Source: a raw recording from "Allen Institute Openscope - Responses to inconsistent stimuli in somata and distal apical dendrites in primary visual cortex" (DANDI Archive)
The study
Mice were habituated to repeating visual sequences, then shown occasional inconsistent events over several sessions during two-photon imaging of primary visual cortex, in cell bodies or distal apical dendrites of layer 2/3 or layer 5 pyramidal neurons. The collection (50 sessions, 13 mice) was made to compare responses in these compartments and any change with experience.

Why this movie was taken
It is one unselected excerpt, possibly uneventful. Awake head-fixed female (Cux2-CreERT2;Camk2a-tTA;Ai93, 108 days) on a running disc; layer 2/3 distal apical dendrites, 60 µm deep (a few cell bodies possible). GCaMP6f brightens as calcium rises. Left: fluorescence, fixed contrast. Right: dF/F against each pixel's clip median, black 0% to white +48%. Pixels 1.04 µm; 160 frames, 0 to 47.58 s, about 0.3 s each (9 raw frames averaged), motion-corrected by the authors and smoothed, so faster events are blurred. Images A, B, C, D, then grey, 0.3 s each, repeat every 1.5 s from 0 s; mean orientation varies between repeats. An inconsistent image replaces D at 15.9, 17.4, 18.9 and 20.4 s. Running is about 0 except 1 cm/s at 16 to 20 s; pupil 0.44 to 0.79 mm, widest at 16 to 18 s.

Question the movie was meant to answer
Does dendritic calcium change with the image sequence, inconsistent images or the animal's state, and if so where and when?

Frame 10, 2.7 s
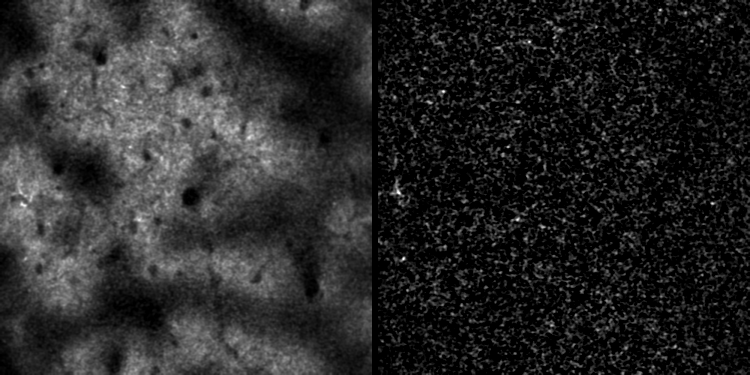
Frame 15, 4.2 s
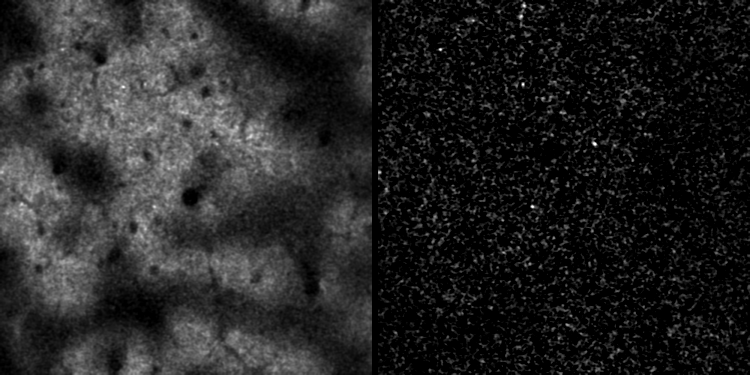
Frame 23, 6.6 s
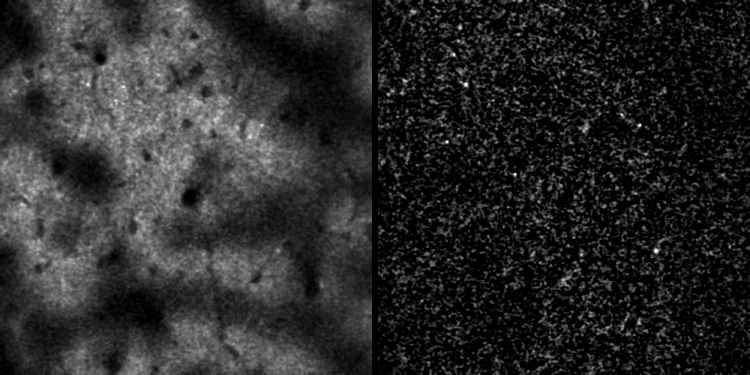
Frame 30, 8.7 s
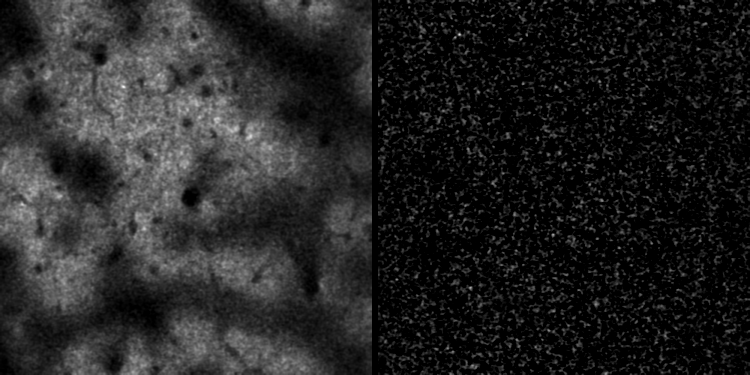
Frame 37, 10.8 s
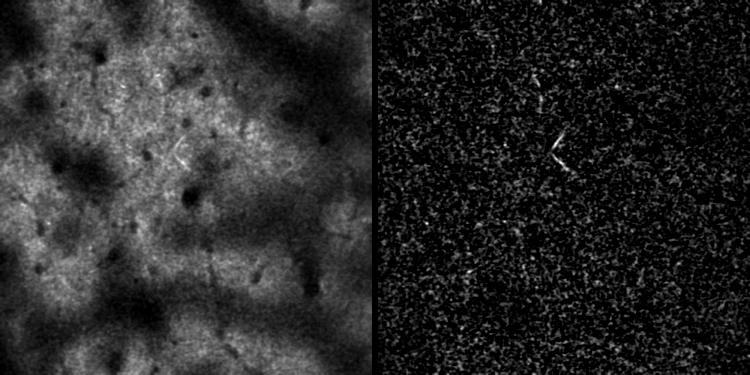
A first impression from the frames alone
Sparse dendrites seem to keep a preferred phase of the image sequence although they skip most cycles. Several dendrites that fired more than once did so at similar phases. The lower-right segment and arc fired at B (3.3 and 7.8 s). The overlapping V/long process fired at B (10.8 and 36.2 s). The vessel-side segment peaked at C (30.5 and 33.5 s). All six fork episodes began in C or D. The upper-left trio and the two-limbed dendrite do not follow one phase. This would fit selective visual input gated by low excitability, by inhibition, or by the cycle's mean orientation. Two events per dendrite is very few, and the dendrites were picked after the fact, so chance remains a real alternative.

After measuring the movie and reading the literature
Sparse dendrites weakly favour particular images in a sequence
Patches of fine dendrites in mouse visual cortex responded slightly more often than chance near the same picture of a repeating sequence (65 of 228 sites agreed between halves of the clip, about 46 expected), but their large, rare flashes were not shown to be tied to one picture.

What the claim needs first. The full-session held-out test and regression on mean orientation cannot be run from this clip. The test on large events alone was run and came out against the claim: odd and even cycles did not agree (r=0.008, p=0.43), where near-complete locking would give about 0.2. The pairwise test is also not specific: 19 of 28 repeating units kept their onsets within 0.45 s (13.5 expected), but 29 of 47 did so in a flow movie with no Gabor cycle.

Distal dendrites here are mostly quiet. Of 228 detected sites, about 180 had large events in one cycle only. Three of the reader's four examples hold: the fork began six of six episodes at C or D and was at baseline in skipped cycles; the lower-right segment with its arc fired twice at B, with a weak later event in the segment mask; the vessel segment fired twice at C. The V and long process are different dendrites. The excluded trio does begin near D to grey each time.

What survives is a graded preference. After removal of the shared population response, phase profiles agreed between odd and even cycles (r=0.150, null s.d. 0.042), and the best image was the same in 65 of 228 sites (28.5% against 20.0%). The other Gabor movie, from a second mouse, agreed (41 of 138), three of three flow movies did not, and in both Gabor movies 1.5 s was the only significant period of eleven. Injected bumps were found in every movie.

How far this reaches. Displaced masks are also tuned (0.094), so neighbours or patterned neuropil contribute. Averaging limits phase to one image and excerpting leaves two events for most repeaters; that could make the named pairs by chance, but the same processing gave nothing in flow movies. Motion by phase is at most 0.03 px, and the modulation scales with fluorescence, against a light leak. Axial motion was tested only by proxy.

Cause is untested. Fixed patch positions with varying orientation make weak, unreliable image selectivity the ordinary reading; gating by inhibition or excitability has no evidence here. The nearest paper, PMC10192216, plots sequence-locked responses of selected reliable ROIs (Fig. 5a caption), and element-selective layer 2/3 cells are known. Left as new is only a held-out measure of this weak preference in sparse dendritic sites, in two clips from two mice.

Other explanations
1. Chance and post hoc choice, for the large events and named dendrites: about 45%. For: two events each; one of four named examples fails; events-only null; flow false positives 29 of 47 units; pairwise cosines at 1.2 and 1.3 s (0.32, 0.28) match 1.5 s (0.28). Against: pairwise p 0.003 to 0.029 without needing named dendrites. For the graded signal chance is under 3%: two of two Gabor clips, zero of three flow clips, only at 1.5 s.
2. Unresolved neighbouring dendrites or locally patterned neuropil: about 50% that it supplies a material part of the graded effect. For: masks displaced 15-35 px are tuned in both Gabor movies (r=0.094, p=0.006; 0.118, p=0.002), and in the main clip tuning persists with events removed (0.115) while events alone show none. Against: true masks are higher in both (0.155, 0.318), and in the second Gabor movie events alone are tuned (0.197).
3. Shared population locking alone: about 5%. Whole field locks strongly, but tuning survives removal of the population profile.
4. Monitor light leak or stimulus-locked motion: under 3%. Modulation scales with fluorescence (C bin +1.57 grey levels in bright pixels, +0.32 in dark ones), phase-mean shifts are 0.03 px or less, and image match to the mean is flat at 0.809 to 0.812 (s.e.m. 0.001). The small dark-pixel change (+0.32 on 7.6) does not exclude a trace leak, and axial motion is tested only by this proxy.
5. Gating by mean orientation, inhibition or excitability: untested. Needs cycle orientations, cell-type or voltage data.

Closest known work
NEAREST: PMC10192216, opened. Same: same dataset, ROI responses locked to the A-B-C-D-G sequence (Fig. 5a by caption). Differs: consistently responsive ROIs were selected. Left as new here: only a held-out measure, in two clips, that unselected sparse dendritic sites have weak site-specific image phase.
PMC10860604, opened in passages: same dataset; orientation information differs between images in dendrites. Differs: population decoding and D/U contrast.
PMC10849505, opened in passages: L2/3 mouse V1 neurons selective for one element of ABCD grating sequences, sparser after training. Differs: somata, fixed gratings.
PMC7018721, opened in passages: sparse and variable V1 neurons carry image content. Differs: natural images, somata.
PMC6974354, opened in passages: L5 tuft events and orientation selectivity in V1. Differs: L5, drifting gratings.
PMC10244179, opened in passages: visual stimuli drive tuft events in V1. Differs: L5 IT cells, positioned stimuli.
PMC6879601, abstract only: L2/3 tuft removal leaves orientation tuning unchanged.

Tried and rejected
Unmerged site test, p=0.002 to 0.009 on onset, counted coactive branches several times; replaced by merged units. Peak times instead of onsets weaken it (p=0.04 to 0.06). The unmerged count of 26 of 41 sites within 0.45 s is not used for the same reason. V and long process as one dendrite: rejected. Subthreshold signal in the fork's skipped cycles: none. Pairwise test as proof: rejected, since flow movies pass and other periods match. Periods other than 1.5 s in the odd/even test: none significant in the two Gabor movies; one of 11 in flow movie rec_15962881 (1.2 s, p=0.02).
Processing check: averaging 9 raw frames gives about five fixed phases per cycle, so onset is known only to one image and faster events are blurred; the same averaging in the flow movies gives no odd/even effect, and jitter by whole frames gives the same pairwise answer (p=0.003). Masks were found in the whole clip but not by phase. The clip-median baseline and 47 s excerpt limit event number (two for most repeaters); they could create a two-event pattern by chance but not the agreement between halves. Not runnable: regression on mean orientation, inhibition, pupil and running (cycle orientation absent; behaviour only as 2 s means), and the reader's half-of-full-session test.

